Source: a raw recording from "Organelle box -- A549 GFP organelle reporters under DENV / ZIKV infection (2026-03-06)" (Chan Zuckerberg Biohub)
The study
Live A549 human lung adenocarcinoma cells, each well carrying one GFP-tagged organelle marker, are imaged in 3D every 6 h in two uninfected wells, one Dengue-virus well and one Zika-virus well. This field is one of 9 from Zika well D3 with this marker; 9 Dengue fields (C3) and 17 uninfected fields (A3, B3) share layout and contrast. Fields of one well may overlap and are not independent replicates.

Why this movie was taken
It is one recording of a systematic collection, not chosen for what it shows, and may be uneventful. Left panel: GFP-tagged VPS35, a marker for retromer / endosomes, as a maximum projection that may not span the cells' whole depth (gamma 0.7; brightest parts can saturate). Right panel: label-free phase of the same field, one plane. No channel reports which cells are infected. Four frames, 0, 6, 12 and 18 h after the first; filming began a few hours after virus was added, dose not given. 0.353 µm per pixel. No bleaching, drift or focus correction was added; cells can move, divide or detach unseen between frames.

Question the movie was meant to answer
Do the VPS35 signal, cell shape or cell number change over 18 h in the Zika well, and does any change differ from uninfected wells?

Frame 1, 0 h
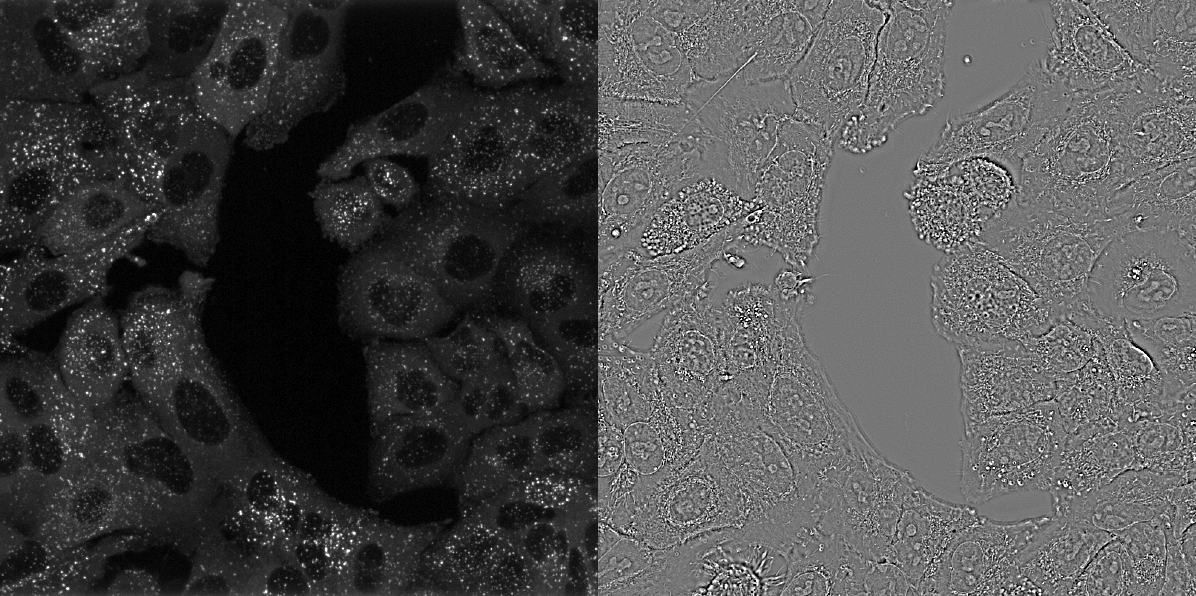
These A549 lung epithelial cells carry GFP on VPS35, the core of the retromer complex. In other work, VPS35 with VPS26 and VPS29 cycles between the cytosol and endosomes, where Rab7 and sorting nexins such as SNX3 recruit it [PMC6031384] to rescue receptors from lysosomal degradation and return them to the Golgi or plasma membrane. Zika virus enters by endocytosis, fuses from acidified endosomes and replicates on remodelled ER, so the experiment asks whether infection disturbs the retromer compartment, cell shape or survival.

Here both retromer pools are visible: discrete puncta, probably endosomes, over a diffuse cytosolic haze that is largely excluded from the oval nuclei. Specks over nuclei probably lie above or below them in the projection. The cells form a spread, nearly continuous sheet around a cell-free gap, and one borders it with a long, smooth, taut-looking edge. Retromer loading varies: some cells carry fine, sparse puncta, while cells at the gap's lower end hold dense clusters of larger, brighter ones. At the bottom of the field one cell has already drawn in, leaving radiating retraction fibres across bare substrate; it may be rounding for mitosis, but the field cuts it off. A few compact cells are coarsely granular in phase; uninfected wells hold similar cells, so this is no infection sign by itself. Most cells look intact, but filming began hours after virus addition, so this is not a pre-infection baseline, and nothing identifies infected cells.

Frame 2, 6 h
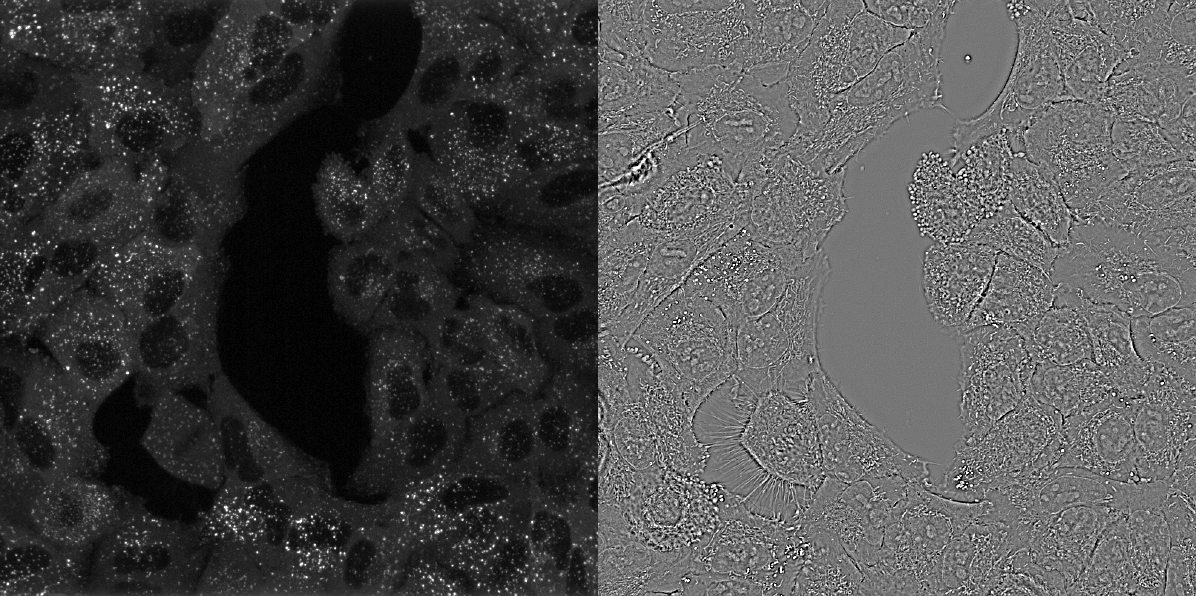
The sheet is still active: epithelial cells have bridged the upper part of the cell-free gap, isolating a small oval opening, and have filled the small hole along its left border. That probably reflects spreading and migration. At the bottom of the field, the rounded cell is gone and flat cytoplasm with an interphase-like nuclear shadow covers its bare surround, so it or its neighbours have spread there.

The new gap at lower left probably comes from mitotic rounding rather than cell loss. The cell beside it has drawn in to a compact polygon, leaving radiating retraction fibres that, in other work, keep dividing cells attached to the substrate. Its oval nuclear shadow is absent; instead a dim oblique bar crosses the cytosol, as condensed chromosomes at a metaphase plate would exclude VPS35-GFP. Its fine, sparse puncta are scattered throughout, as expected once the nuclear envelope has broken down. Division has not been seen.

Elsewhere retromer remains punctate and uneven, with dense bright clusters still at the gap's lower end. Coarsely granular cells persist at its right edge without obvious detachment. No field-wide retromer change or cell death is evident, but infection status remains unknown.

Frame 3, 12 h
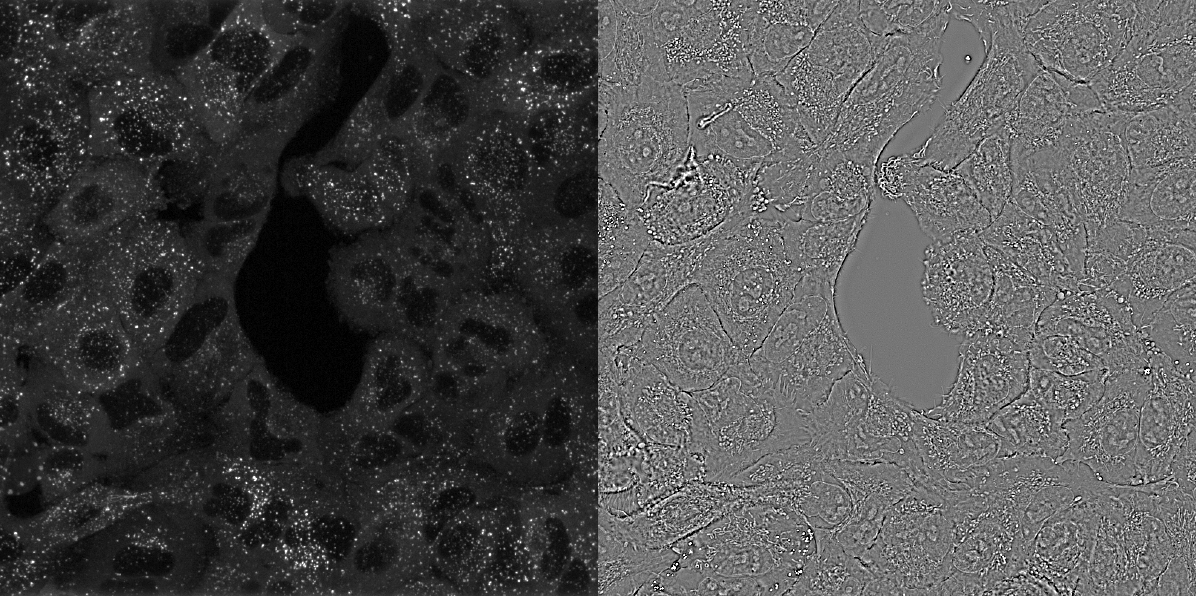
The epithelial sheet keeps closing its gaps, so at least enough cells here remain motile and adherent to do so: the open area falls from about 5,300 to 2,800 µm². Cells have advanced about 30 µm into the lower end of the main opening, probably by spreading and crawling, and the smooth left margin has moved in by about 9 µm while the right margin has, on average, stayed put. The bridge seen at 6 h did not hold in place: the upper opening now extends down as a narrow slit, and a new contact lies lower, where a small granular lobe from the right meets the left margin.

The mitotic-looking cell has lost its compact shape and metaphase-like bar, and flat cytoplasm covers its gap. It probably left mitosis and respread with help from its neighbours, but division fell between frames and I cannot assign daughters. Angular and lobed nuclei lie nearby; one lobed neighbour was already present at 6 h, so they are not clear infection signs. Farther down, at the field's left edge, another cell has pulled back from a small gap strung with retraction fibres, so local rounding or retraction continues as the sheet closes.

The cells on the upper right border look flatter and less coarsely granular, weakening the stress reading. VPS35 remains punctate and uneven, with bright clusters persisting below the gap: no field-wide retromer change.

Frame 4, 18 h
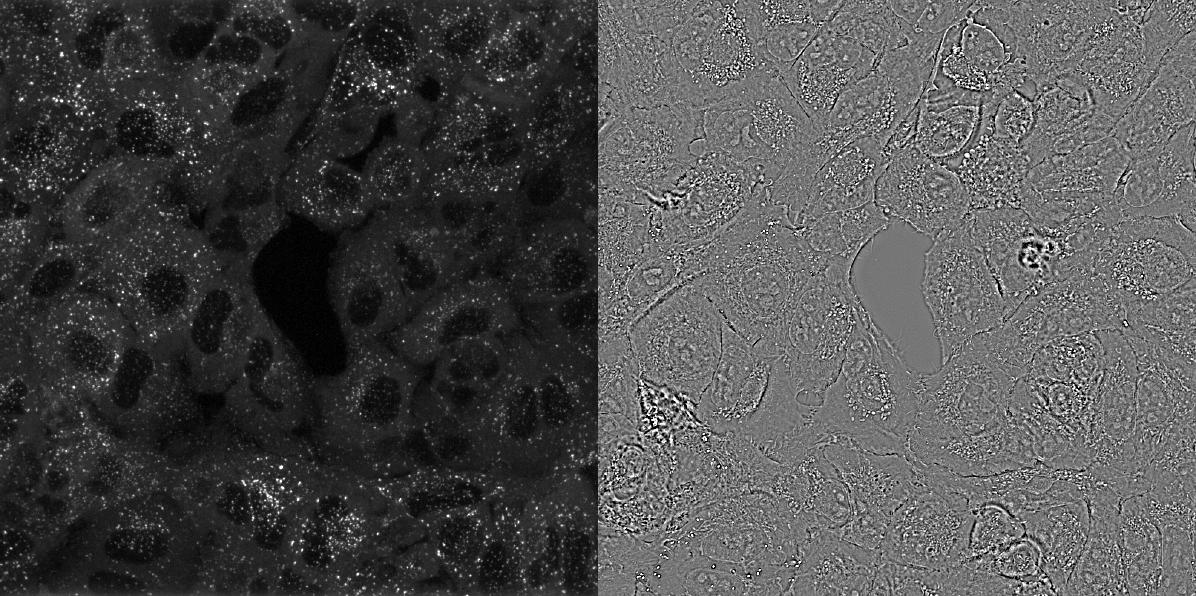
The epithelial sheet continues to close its opening: the main gap has shrunk to roughly half its 12 h area (about 2,200 to 1,150 µm²), with cells advancing around its lower end and the smooth left margin moving in by another 9 µm. The right border cell has exchanged a spiky margin for a smooth, broad one, as expected of a spreading edge. Upper cells have closed the slit to a dim seam. The small crescent-shaped opening beside it is not a remnant of the slit: cells covered that spot at 12 h, so they have drawn apart there.

The two compact, smooth-edged cells flanking that crescent, with dim cytosolic VPS35 and fine puncta, could be recent sisters still respreading; their rounding would explain the new opening. Another compact pair lies near the bottom, where a flat cell with a single clear nucleus lay at 12 h, which also fits a division. Neither division was seen, and rounding from stress remains possible. Two new phase-dense clumps, one over cells right of the gap and one at lower left, could be dying cells' remains or debris, but there is no widespread detachment.

VPS35 stays punctate over a cytosolic haze, at about the same puncta density as in earlier frames (75 to 79 per 1,000 µm² of cell area), and bright clusters persist below the gap. Retromer therefore shows no field-wide redistribution over 18 h. This could reflect few infected cells, late effects or a resilient compartment; deciding requires infection markers.

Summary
Retromer, of which VPS35 is the core, is known to cycle between cytosol and endosomes, where it rescues receptors from degradation. These A549 cells show both pools throughout: puncta, probably endosomal, over a cytosolic haze largely excluded from nuclei. Puncta load differs strongly between neighbours, and dense bright clusters below the gap appear in all four frames.

Around this stable pattern, the epithelial sheet closed most of a large cell-free gap, from about 7,000 µm² at 0 h to 1,150 µm² at 18 h. By 6 h cells had bridged its upper part; by 12 h that bridge had reorganised, with a new contact lower down; by 18 h the upper slit was a dim seam and only a small main opening remained. A crescent beside the seam was newly opened between compact cells. Spreading and crawling probably drove closure, perhaps helped by proliferation.

One cell at the bottom was drawn in on retraction fibres at 0 h and its site was covered by 6 h. Another at 6 h looked mitotic, with retraction fibres and a metaphase-like bar; flat cytoplasm covered its site by 12 h. Compact pairs at 18 h may be recent sisters. No widespread death or detachment appeared.

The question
The movie answers this partly. Across 0–18 h, VPS35 shows no field-wide change: puncta density stays at 75–79 per 1,000 µm² of cell area, puncta hold about 15–16% of the signal, and the cytosolic haze is steady within about 6%. Four uninfected fields from two wells behave alike (69–81 per 1,000 µm²; 12–20%), so no Zika-specific retromer change is detected at field level. Cell shape does change: border cells flatten and spread (0 versus 12 and 18 h), and a few cells round or compact (0, 6, 12 and 18 h). Gap closure, granular compact cells and rounded cells with retraction fibres also occur without virus. Cell number was not counted; cell cover rises from 83% to 97% here and from 62–67% to 77–88% in the uninfected fields, so there is no obvious net loss, though cells may also have entered the field. One possible difference is that strongly contrasted, thick-looking cell area rises at 18 h here (about 4% to 7%) and slightly in a second Zika field, but stays flat or falls in the uninfected ones. Crowding could explain it, and both Zika fields share one well. With infection unmarked and no pre-infection baseline, a stable average could hide effects in a few infected cells. In other work, wild-type A549 cultures given a low dose of Zika virus lost no confluency over six days [PMC7349056], so survival to 18 h says little about infection.

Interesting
1. The bright retromer clusters below the gap lie among several small, nucleus-like shadows at all four times. A boundary in phase divides them between at least two neighbouring cells, which could be multinucleate or have lobed nuclei and be gathering endosomes beside them. Similar clusters beside grouped nuclei occur in uninfected wells, so infection is not needed. Low confidence in multinucleation. Test with DNA, membrane and endosome (Rab7, EEA1) stains.

2. The left gap margin is smooth and concave while the right is more ragged (6–18 h), and the smooth side does most of the closing: about 22 µm over 18 h at mid-gap, against about 4 µm on the right. A contractile actin cable or a coherent spreading front could drive it. Moderate to high confidence in the asymmetry, low in its cause. Test with live actin and myosin labels, frames every few minutes and myosin inhibition.

3. Coarsely granular cells at the upper right border (0, 6 h) give way to flatter, less granular ones (12, 18 h), though a granular cell still lies beside the new crescent at 18 h. Reversible stress, lipid-droplet turnover or simple spreading could explain this, as could replacement by neighbours; uninfected wells hold similar granular cells. Moderate confidence in the change; identity is not tracked. Test with faster imaging, lipid and lysosome dyes and viral envelope staining.

